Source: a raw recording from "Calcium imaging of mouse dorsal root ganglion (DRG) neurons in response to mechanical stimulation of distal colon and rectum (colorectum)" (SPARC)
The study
The authors remove the mouse colorectum with its spinal nerves and attached T12 to S1 ganglia, keep them alive in warm Krebs solution, stimulate the colorectum mechanically and chemically, and image which sensory neurons respond and where they lie.

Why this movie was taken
It is one of many recordings covering different ganglia, mice and stimuli, and was not chosen for what it shows. It films the S1 ganglion of a female mouse, 15.5 weeks, saline group. VGLUT2 neurons express GCaMP6f (brighter when calcium rises); only a small share of a ganglion's neurons serve the colon. The stimulus, read from the file name, is probably graded colorectal distension (steps from 15 to 60 mmHg); onset times are not recorded. Top panel: widefield fluorescence, reduced in size. Bottom panel: same field, aligned, showing each spot's rise over baseline relative to its surroundings (black none, white 5%), lightly smoothed. It hides field-wide changes; focus shifts, movement or debris can light it up, and rings or crescents are probably dust on the optics. 175 frames, about 0.2 s apart, over about 35 s (timing inferred from this mouse's other recordings); one frame in 12 kept, so brief events can be missed. Scale not recorded.

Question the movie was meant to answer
Do any neurons in this ganglion change their calcium signal during the recording, and if so which, when and for how long?

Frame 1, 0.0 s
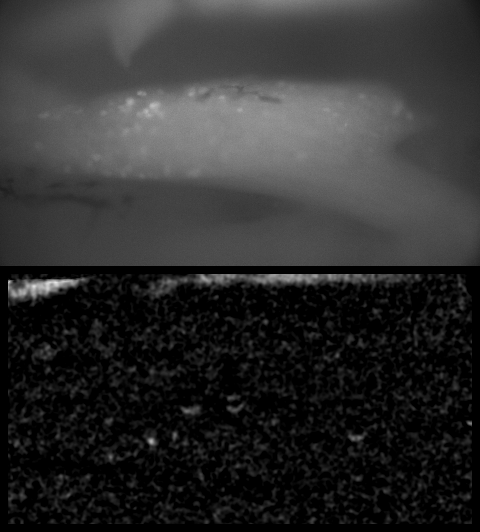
The S1 ganglion holds the cell bodies of sensory neurons whose axons run out to pelvic organs, including the colorectum, and centrally to the sacral spinal cord. Stretching the gut wall opens mechanically gated channels in the afferent endings. Spikes then travel up the axon and can invade the soma, where voltage-gated calcium channels open and GCaMP6f brightens. Repeated spikes sum, so the signal reports a burst and decays over perhaps a second after firing stops. Graded distension, if that is the stimulus, would separate low-threshold afferents from those recruited only at noxious pressures; most neurons here serve other targets and should stay silent.

At this moment the ganglion looks largely at rest. Bright somata cluster near one end and along both margins, while a diffuse glow, probably from deeper cells and axons, fills the middle. Standing brightness reflects indicator level, depth and resting calcium, so it does not mark active cells. The change map shows one compact spot at the margin opposite the brightest cluster, close to visible somata: possibly a neuron with slightly raised calcium, possibly slight movement. The crescents in the ganglion look like dust, and the band beyond the ganglion is not neuronal.

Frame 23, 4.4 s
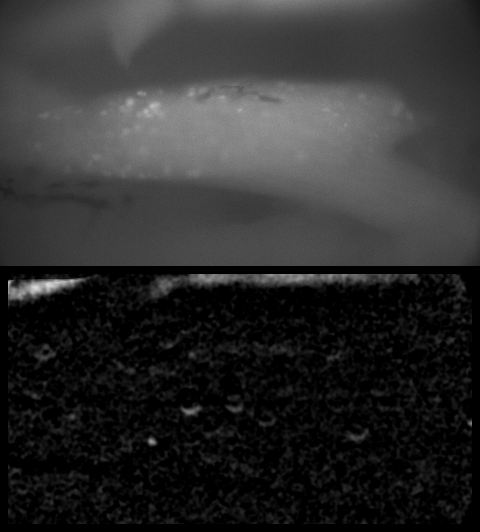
One neuron in or beside the bright cluster probably fired a brief burst just after the recording began. Its soma signal appears at 0.4 s, peaks near 1.4% at 0.6 s and is lost by about 1.4 s, while the dust crescents stay steady. A rise within two frames and a decay over about half a second fit a few spikes followed by calcium clearance. The rest of the cluster holds its standing fluorescence.

The compact spot at the margin opposite that cluster stays lit in the same place, but its signal falls by about a third between 2.2 and 2.8 s and recovers by 4.0 s. The crescents do not change with it, so a small fixed displacement explains this poorly. If it is a soma, its calcium has stayed raised for longer than one burst would hold it, so the cell is probably firing at a low, uneven tonic rate.

A fainter spot beside it is present at first and mostly lost by about 1.4 s. That would fit calcium being cleared after a brief burst, but it is too near the background to count as a response. The crescents persist unchanged, supporting dust.

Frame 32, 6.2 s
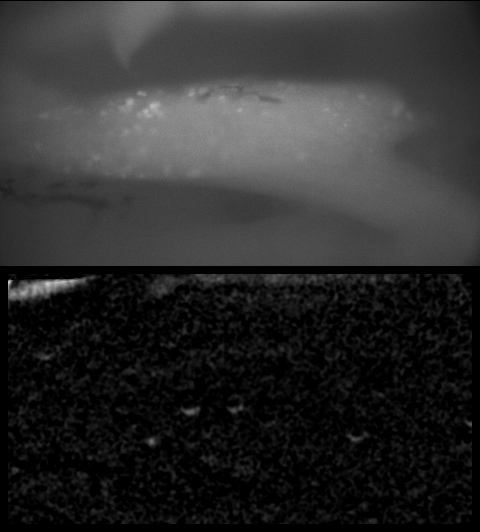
One neuron probably fired a brief burst. A compact spot appears between 4.8 and 5.0 s near the margin that carries the bright cluster, but farther toward the ganglion's other end and close to visible somata. It holds through 5.2 s, is faint at 5.6 s and is gone by 6.0 s. A fast rise and a decay in under a second fit calcium entering the soma with a few spikes and then being cleared. Its neighbours and the dust crescents stay steady, which argues against movement, though passing debris remains possible. With no stimulus onset and only one cell involved, spontaneous firing explains it as well as a rapidly adapting colonic afferent.

The persistent spot on the opposite margin dims from 6.0 s, before the crescents do, hinting that this cell's calcium is falling. By 6.2 s the field appears to shift slightly and the crescents fade too, so part of the loss may be movement.

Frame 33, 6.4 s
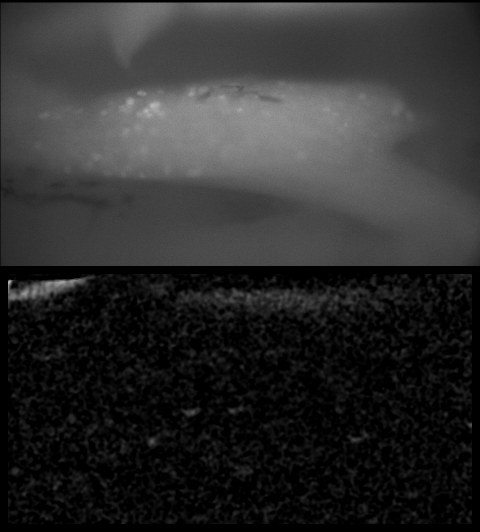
No additional neuron is recruited in this 0.2 s step. The ganglion itself is moving: its somata and margins shift together, and no single cell brightens. A pull on the attached spinal nerve, as the colorectum is stretched or contracts, could displace the ganglion this way. A similar shift occurs in this ganglion's other distension recording but not in its mucosal-flow recording, so this may be the start of a pressure step, though solution flow cannot be excluded from one shift. The diffuse band now lit beyond the ganglion contains no somata and fits that shift.

The persistent spot on the margin opposite the cluster fades further, to less than half its earlier level. The dust crescents fade too, but later: the spot had already lost about 40% by 6.2 s, when the crescents had barely changed. The cell's calcium was therefore probably falling before the tissue moved, with movement perhaps adding to the loss. The neuron that probably fired around 5 s stays dark, with no sign of a second burst.

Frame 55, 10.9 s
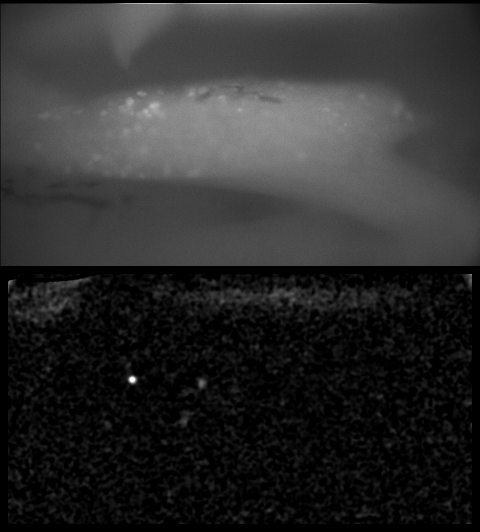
One neuron in or beside the bright cluster now fires strongly, the clearest response so far. Its soma signal is absent at 9.7 s, faint at 10.1 s and far brighter by 10.9 s, in the same place as the brief burst at 0.6 s. Such a rise fits calcium entering with a train of spikes and summing faster than it is cleared. It starts about 3.5 s after the ganglion shifted, so if that shift marks a pressure step, this is no immediate response to it.

The ganglion stays displaced throughout, and three weaker somata brighten gradually after the shift: one deep to the dark streaks (from about 7.2 s), one farther from the cluster, and a faint one near the cluster-side end. The dust marks settle at once, whereas the first of these takes about a second longer. That lag fits calcium building up during firing, so these may be slowly adapting afferents answering a held stretch. A nearby mark rises with the shift itself and fades slowly; it lies close to dust, so its origin is unclear.

The neuron on the cluster-side margin that fired near 5 s fires again, peaking at 8.2 s and fading by about 9.3 s. The long-lasting spot on the opposite margin is lost by 7.2 s, as expected if that cell stopped firing.

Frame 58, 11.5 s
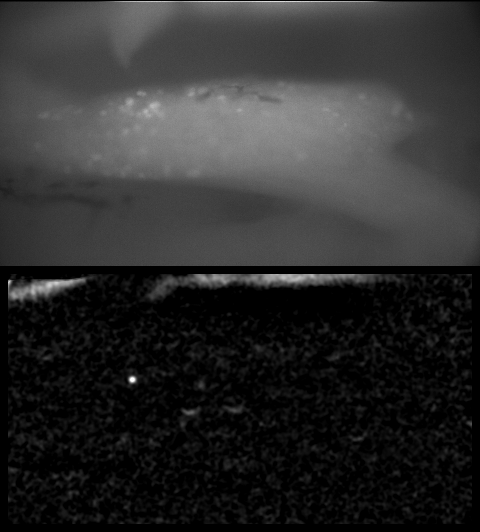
The responding neuron in or beside the bright cluster keeps its soma calcium high, and no other cell visibly joins it. Its signal stays strong, compact and in place from 10.9 to 11.5 s, while the ganglion shifts back and the dust crescents reappear. Movement that remakes the crescents but leaves this spot unchanged makes a real calcium rise more likely. The spot sits at the top of the map's range, so calcium could still be climbing, holding level or starting to fall. Continued firing would explain it, as would slow clearance after one strong burst.

The ganglion was held displaced for about 5 s before this return. Earlier work on this preparation distended the colorectum in 5 s pressure steps (PMC6513768), so the return may mark the release of one. The interior neuron deep to the dark streaks is fading as the tissue returns, but more slowly: about half its signal remains at 11.5 s, when the crescents are already re-formed. A lag like this fits an afferent that stops firing when the gut is released and then clears its calcium, although displacement could contribute.

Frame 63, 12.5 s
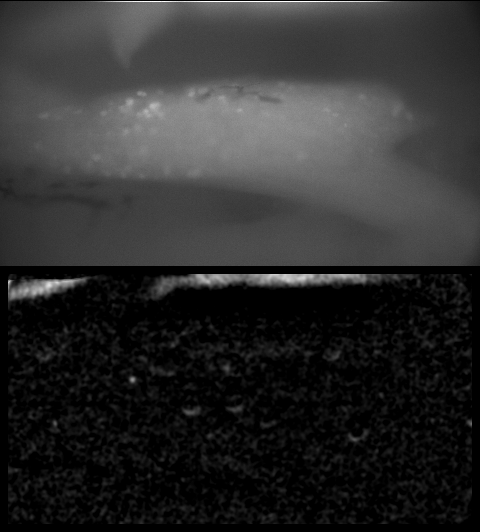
The responding neuron in or beside the bright cluster has probably stopped firing, or slowed sharply, and is now clearing its calcium. Its soma signal is still strong at 11.7 s, weakens steadily and is less than half its peak by 12.5 s. Pumps and mitochondria probably remove the calcium, with GCaMP6f's own unbinding adding some delay. The main dust crescents change little during this fall, so movement is unlikely to explain it. The visible response has lasted about 2.5 s and is not quite over, which favours a burst over sustained firing. The fall begins soon after the ganglion returned at about 11.3 s, so release of a distension could have ended the firing; but the burst started late in that hold, so a passing gut contraction or spontaneous activity could equally produce it.

The interior neuron deep to the dark streaks finishes its decay, nearly lost by 12.3 s, about a second after the tissue settled. No second neuron is convincingly recruited. A faint spot near the cluster-side margin, by visible somata and dark streaks, appears around 12.1 s and persists, but weak new arcs emerge with it, so a slight shift is likelier than firing.

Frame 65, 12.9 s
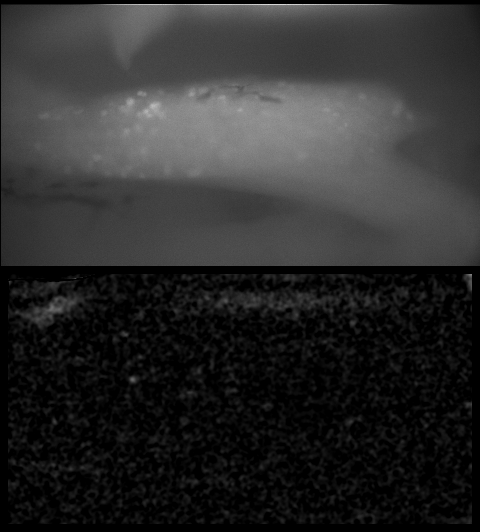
The responding neuron in or beside the bright cluster is still clearing calcium. Its soma signal remains a compact spot in the same place and loses about a quarter of its height between 12.5 and 12.9 s, much the same proportion as in the preceding 0.4 s. One exponential-like decay of a little over a second describes this, so ordinary pumping with little or no further firing is enough to explain it. The visible response now spans about 2.8 s.

The whole preparation shifts again during this interval, about 6.5 s after the first shift, and the dust crescents nearly vanish. This cell keeps its signal, which strengthens the case for a real calcium change. If the shifts mark pressure steps, a second one is starting as this cell recovers. The faint spot by the dark streaks fades together with the crescents, supporting movement rather than firing there.

No other neuron is recruited. A weak new spot at 12.9 s lies outside the ganglion, at the tip of the neighbouring pointed tissue, so it is probably an edge displaced by the shift.

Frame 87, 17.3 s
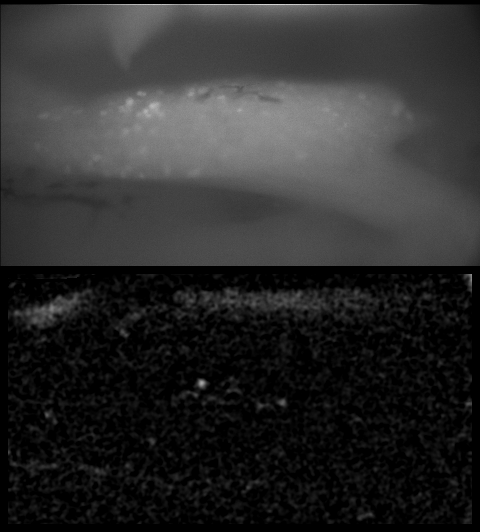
Three neurons probably respond to a second held stretch. The ganglion stays displaced from about 12.9 s, farther than before, and the same three somata brighten again: the one deep to the dark streaks, the one farther from the cluster, and a compact one near the cluster-side end. The dust arcs settle at once, whereas these cells reach half their rise 0.6 to 0.8 s later, as calcium would while spikes accumulate. The streak cell climbs until about 15 s and holds, and the one farther from the cluster keeps climbing, which fits slowly adapting afferents. The cluster-side end cell peaks near 15 s and then declines under the unchanged displacement, which fits adaptation. Movement cannot be wholly excluded, but it should not lag itself. A neighbour of the end cell flares briefly near 13.5 s.

The strong responder in or beside the bright cluster returns to rest by about 13.9 s, so its visible response lasted nearly 4 s. It does not fire again here.

On the margin opposite the cluster, the cell that was lit at the start fires again between about 14.9 and 17 s, with a neighbour beside it at 16.7 s, and only a trace remains at 17.3 s. The dust crescents stay steady meanwhile, which favours calcium over movement.

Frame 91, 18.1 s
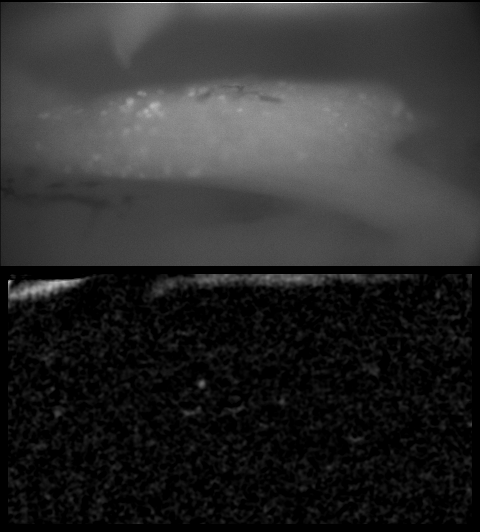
Three neurons that brightened during the held displacement now begin to recover as the ganglion returns, about 5 s after it moved. The one deep to the dark streaks keeps its place in the tissue while the preparation shifts: the dust crescents nearly vanish at 17.7 s and re-form on their other side, yet its signal is still strong at 17.9 s and has lost only about a third by 18.1 s. A signal that travels with the ganglion and lags the shift is unlikely to be dust. It fits an afferent that fired through a distension, stopped at its release and is now clearing calcium, although no matching bright soma stands out.

The second interior neuron, farther from the cluster, falls to about half by 18.1 s, also behind the dust. The cell near the cluster-side end had been weakening already and continues to fade. Their shared timing suggests a common stimulus.

On the margin opposite the cluster, the trace left after the probable burst is nearly lost by 18.1 s, consistent with calcium clearance. The earlier strong responder stays at rest.

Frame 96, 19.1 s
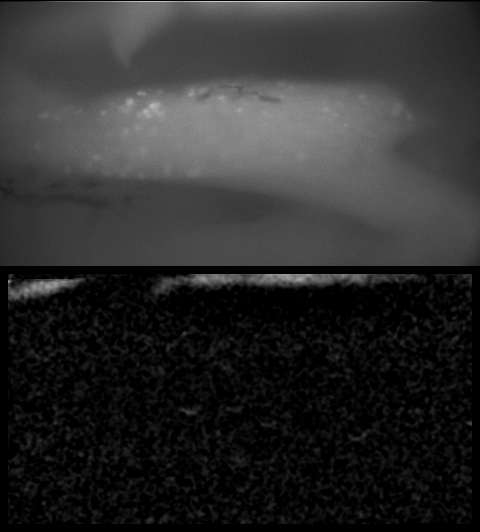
The interior neuron deep to the dark streaks finishes clearing its calcium. Its signal weakens at 18.3 s, is faint by 18.5 s and is near background by 18.9 s. A fall spread over about a second after the tissue returned fits firing that has stopped, with pumps removing calcium and GCaMP6f releasing what it had bound. The second interior neuron, farther from the cluster, and the cell near the ganglion's cluster-side end are lost over the same frames. Neurons with unrelated inputs need not recover together, but afferents that share a stimulus would when it ends, so release of a distension explains this well. The dust crescents complete their change sooner, which argues against displacement alone.

No new neuron is convincingly recruited. Faint spots near the dark streaks and toward the ganglion's other end appear from about 18.5 s but fade with the crescents at 19.1 s, which suggests displacement. The earlier strong responder stays at rest, with no second burst.

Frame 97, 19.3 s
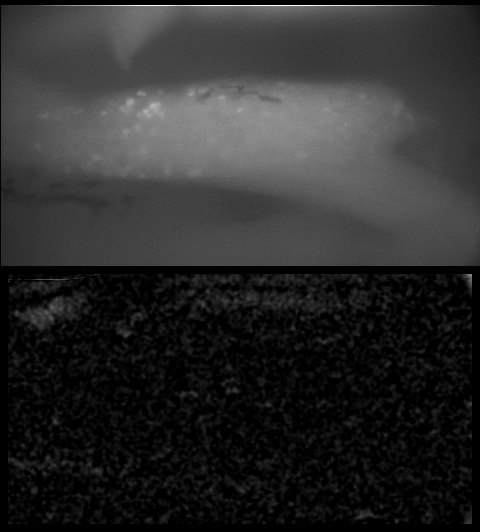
No neuron is convincingly recruited in this 0.2 s step, and the ganglion's sensory cells appear to stay near resting calcium. The strong responder in or beside the bright cluster remains silent, now more than five seconds after its signal was lost. The interior cell deep to the dark streaks has not clearly relit.

What changes is the position of the preparation, which is displaced for a third time. The diffuse band beyond the ganglion collapses, weak patches appear on the neighbouring pointed tissue and its tip, and the faint arcs in the ganglion's interior switch to the opposite side and curve the other way. Fixed dust would do this when displacement reverses; a neuron's calcium would not. The shifts began near 6.4, 12.9 and 19.3 s, about 6.5 s apart, and the first two were each held for about 5 s. That regularity suits the 5 s pressure steps used earlier in this preparation (PMC6513768) better than solution flow, so a third step has probably begun. Its pressure is not recorded.

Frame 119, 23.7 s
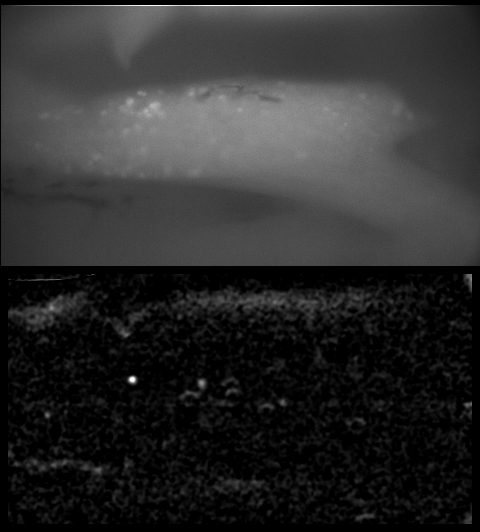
The earlier strong responder, in or beside the bright cluster, fires again. Its soma is dark at 22.9 s, rises from about 23.1 s and is near the top of the map's range by 23.7 s, in the same place as before, fitting a dense spike train. The crescents barely change over that step and its neighbours stay quiet, which rules against movement. The two strong bursts begin about 13 s apart, each some 3.5 to 4 s into a held displacement, but none came in the second hold. A smaller transient in the same soma, from 19.5 to 20.7 s with a peak near 1.4%, was probably a few spikes just after the third shift. Distension, gut contractions or spontaneous bursting could all drive this cell.

Three other somata follow the hold itself. The neuron deep to the dark streaks rises by about 20.1 s, strengthens until 22.3 s and then slowly declines while the dust stays steady, as an adapting afferent would. The one near the cluster-side end reaches its strongest signal so far. The one farther from the cluster climbs more slowly, peaking from about 22.5 s. All lag the shift, so calcium explains them better than movement.

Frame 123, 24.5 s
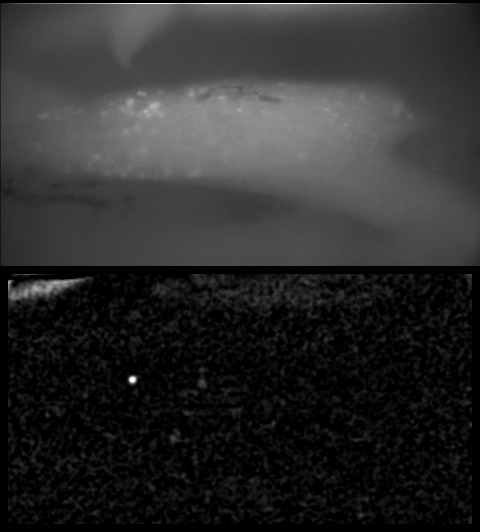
The neuron in or beside the bright cluster keeps its soma calcium high, so it is either still firing or has not yet cleared the calcium from its burst. Its signal stays compact, in place and at the top of the map's range from 23.7 to 24.5 s. The first response held near this level for about 0.8 s before falling; this one has already matched that, with no decline yet visible. Because the map is saturated, a calcium fall could have begun unseen.

The preparation starts to return from about 24.1 s, nearly 5 s after the third shift: the dust crescents and the band along the ganglion's opposite edge fade, while tissue beyond the ganglion lights up. The responder's signal survives this, which strengthens the case for real activity. The three neurons that followed the hold are now declining: the one deep to the dark streaks, which had been weakening since 22.3 s, the one farther from the cluster and the one near the cluster-side end. Release of a distension would let such afferents stop together and clear their calcium.

A faint spot near somata on the margin opposite the cluster emerges by 24.3 s, but its timing with the shift makes firing doubtful.

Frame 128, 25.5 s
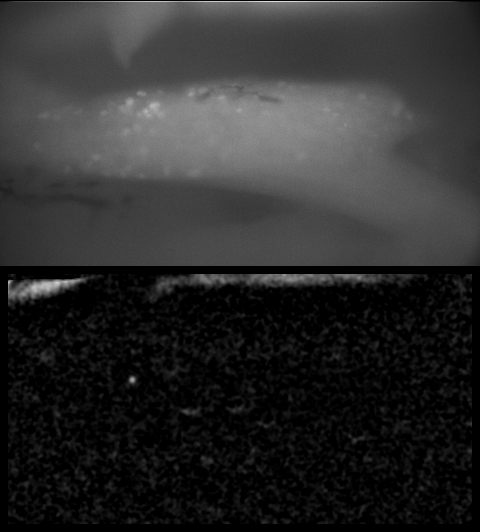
The neuron in or beside the bright cluster has probably stopped firing, or slowed sharply, and is clearing the calcium from its second strong burst. Its soma signal is still near the map's ceiling at 24.5 s, shrinks from about 24.7 to 24.9 s and is only half its peak by 25.5 s, in the same place throughout. The preparation has moved back, so some loss could be displacement, but the reversed dust crescents strengthen until about 25.3 s and then ease while this signal keeps falling, which favours clearance.

The response has so far lasted about 2.4 s, and its short plateau and gradual fall resemble the first one. Both falls began close to the return of the ganglion from a held displacement, so a fading stretch may have ended the firing, although the late start within each hold leaves spontaneous bursting possible.

No other neuron is recruited. The faint spot on the margin opposite the cluster disappears as the crescents emerge, so displacement remains likelier than firing there. The last signal deep to the dark streaks dies away by about 25.3 s, roughly a second after the tissue began to return, as slow calcium clearance would.

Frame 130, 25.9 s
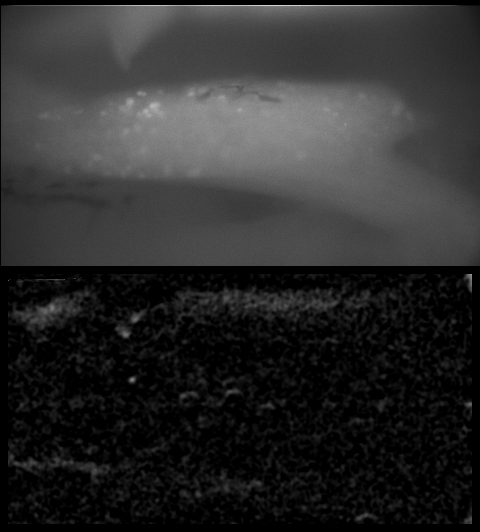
The neuron in or beside the bright cluster is still clearing calcium from its second strong burst, with no sign of renewed firing. Its soma signal falls by about an eighth with each 0.2 s frame from 25.5 to 25.9 s, still in place. The response has now lasted about 2.8 s, and its steady decay resembles the first one, as expected if the same cell's pumps are removing a similar calcium load.

The preparation swings through its baseline position meanwhile: the dust crescents almost vanish at 25.7 s and return at 25.9 s curving the other way. This is the fourth such displacement, again about 6.5 s after the last, so another pressure step has probably begun. The soma signal persists at that crossing, when displacement should contribute least, so the remaining calcium rise is probably real.

The three neurons that followed the earlier holds are still near rest; only the one deep to the dark streaks may be starting to brighten at 25.9 s. The new patches on the pointed tissue and the line beyond the opposite margin lie outside the ganglion and fit displaced edges.

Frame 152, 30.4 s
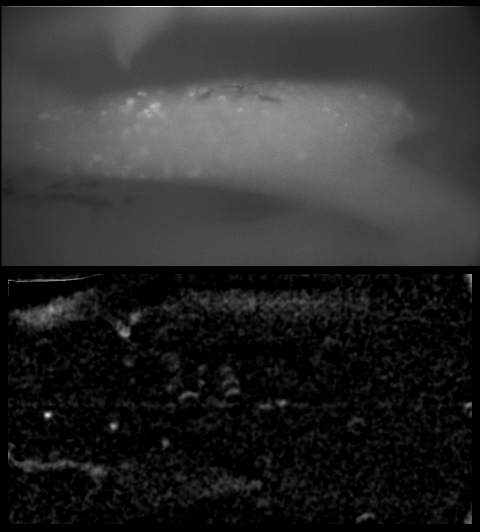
Several neurons respond, probably to a fourth and strongest distension, while the repeated responder returns to rest by about 27.4 s. The ganglion is held farther from rest than before. Near the tapering cluster-side end, a compact spot beside dim somata reappears with a lag of over half a second behind the dust and keeps strengthening to 30.4 s. This cell's peak has grown with each larger displacement, as a slowly adapting afferent encoding pressure would; movement also grows, so the grading alone proves little. The interior neuron farther from the cluster brightens again. The one deep to the dark streaks peaks at 26.9 s and is nearly lost by 28.2 s although the displacement holds, which fits adaptation or failure of spiking at high pressure and is hard to explain by movement. A weaker spot beside it rises with the dust and stays uncertain.

The neuron on the cluster-side margin that fired near 5 and 8 s fires a third brief burst, peaking at 27.6 s and fading by about 28.6 s. Its first burst preceded any displacement, so spontaneous firing is likely.

Another neuron, deeper in and toward the opposite margin, starts to brighten between 29.2 and 29.6 s and is clear by 30.0 s; the steady crescents favour fresh firing. It starts over 3 s into the hold.

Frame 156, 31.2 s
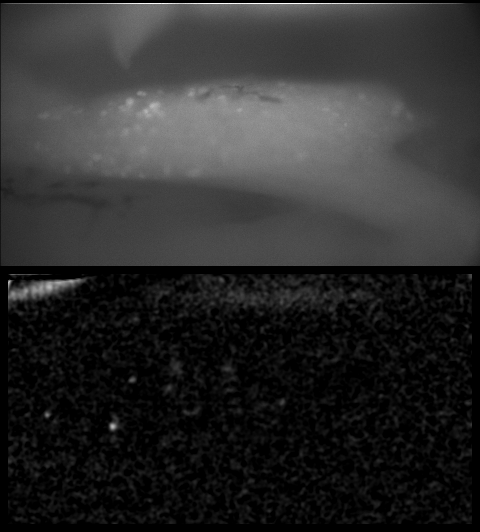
The repeated responder, in or beside the bright cluster, fires another brief burst. Its soma signal starts at about 30.5 s, peaks near 2% at 30.8 s and dims from 31.0 s, in the same place as its strong responses. The dust crescents are almost unchanged at its onset, so calcium entry explains it better than movement, and its small size fits only a few spikes.

The preparation swings back through baseline from about 30.8 s, close to 5 s after it was displaced, so a distension has probably been released. The tapering-end neuron and the interior one farther from the cluster weaken from then and trail the dust, fitting afferents that stop firing on release and clear their calcium.

The neuron deeper in, toward the opposite margin, does the reverse: it keeps its calcium high and brightens slightly by 31.2 s, while the crescents almost vanish and start to reverse. That makes its response look real, but firing that strengthens on release is not what a slowly adapting stretch afferent would show. Its activity and that of the release-sensitive cells therefore probably have different causes. A fainter spot nearer the opposite margin fades with the crescents, so its origin stays uncertain.

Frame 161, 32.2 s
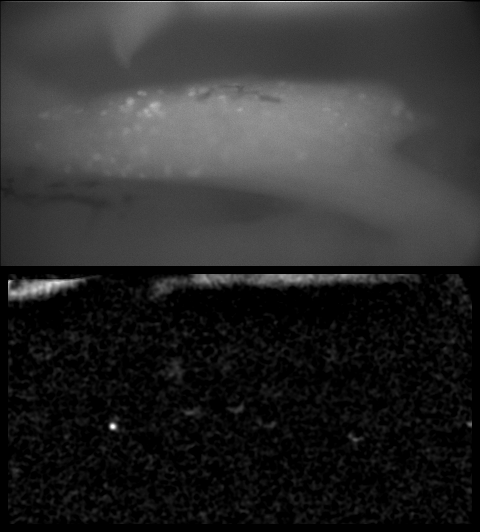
The neuron deeper in, toward the opposite margin, is probably still firing: its compact soma signal strengthens from 31.2 s, nears the map's ceiling by 31.8 s and holds through 32.2 s. Calcium is therefore entering at least as fast as it is cleared, now about 3 s after onset. The preparation has passed through baseline and the dust crescents strengthen in their reversed form, yet this cell stays bright and in place, so movement is an unlikely cause. It is firing more strongly after the presumed distension ended than during it, so held pressure does not account for it; spontaneous firing or an after-discharge would.

The neuron in or beside the bright cluster is a faint trace at 31.4 s and lost by about 31.8 s, so its small response lasted just over 1 s, fitting a few spikes followed by clearance. The tapering-end neuron decays more slowly, from about 1% at 31.4 s to near background by 32.2 s, behind the dust. Such a lag fits calcium clearance after an afferent that fired through the hold.

No new neuron is convincingly recruited. The diffuse patch by the cluster is broader than a soma; it persists after the ganglion has returned, so the shift alone does not explain it, and it could be a cell deep out of focus or slow drift.

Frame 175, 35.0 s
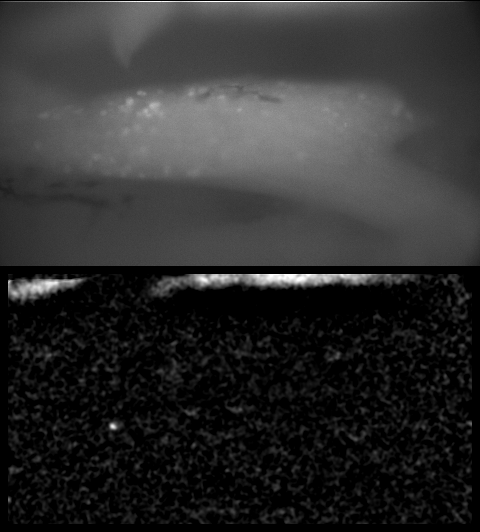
The neuron deeper in, toward the opposite margin, probably keeps firing, though unevenly, until the recording ends. Its soma signal stays compact and fixed among visible somata, but it dips by about a quarter near 33.4 s, recovers by 34.0 s and dips again near 34.8 s. The dust crescents do not follow these swings, so intermittent bursts, each topping up calcium that is being cleared, explain them best. The response has lasted about 5.5 s without a clear offset, longer than either strong burst of the repeated responder. Most of that time falls after the ganglion returned to its rest position at about 31 s, so a slowly adapting afferent held by distension is unlikely. Spontaneous firing fits better: this cell also fires irregularly in the ganglion's mucosal-flow recording and before the first shift in its other distension recording. The recovering dips argue against a settled particle.

The ganglion stays near rest, with no further displacement, and the neurons that followed the holds are silent. No other neuron is convincingly recruited: a faint patch near the margin toward the ganglion's far end stays close to background. The repeated responder also remains silent.

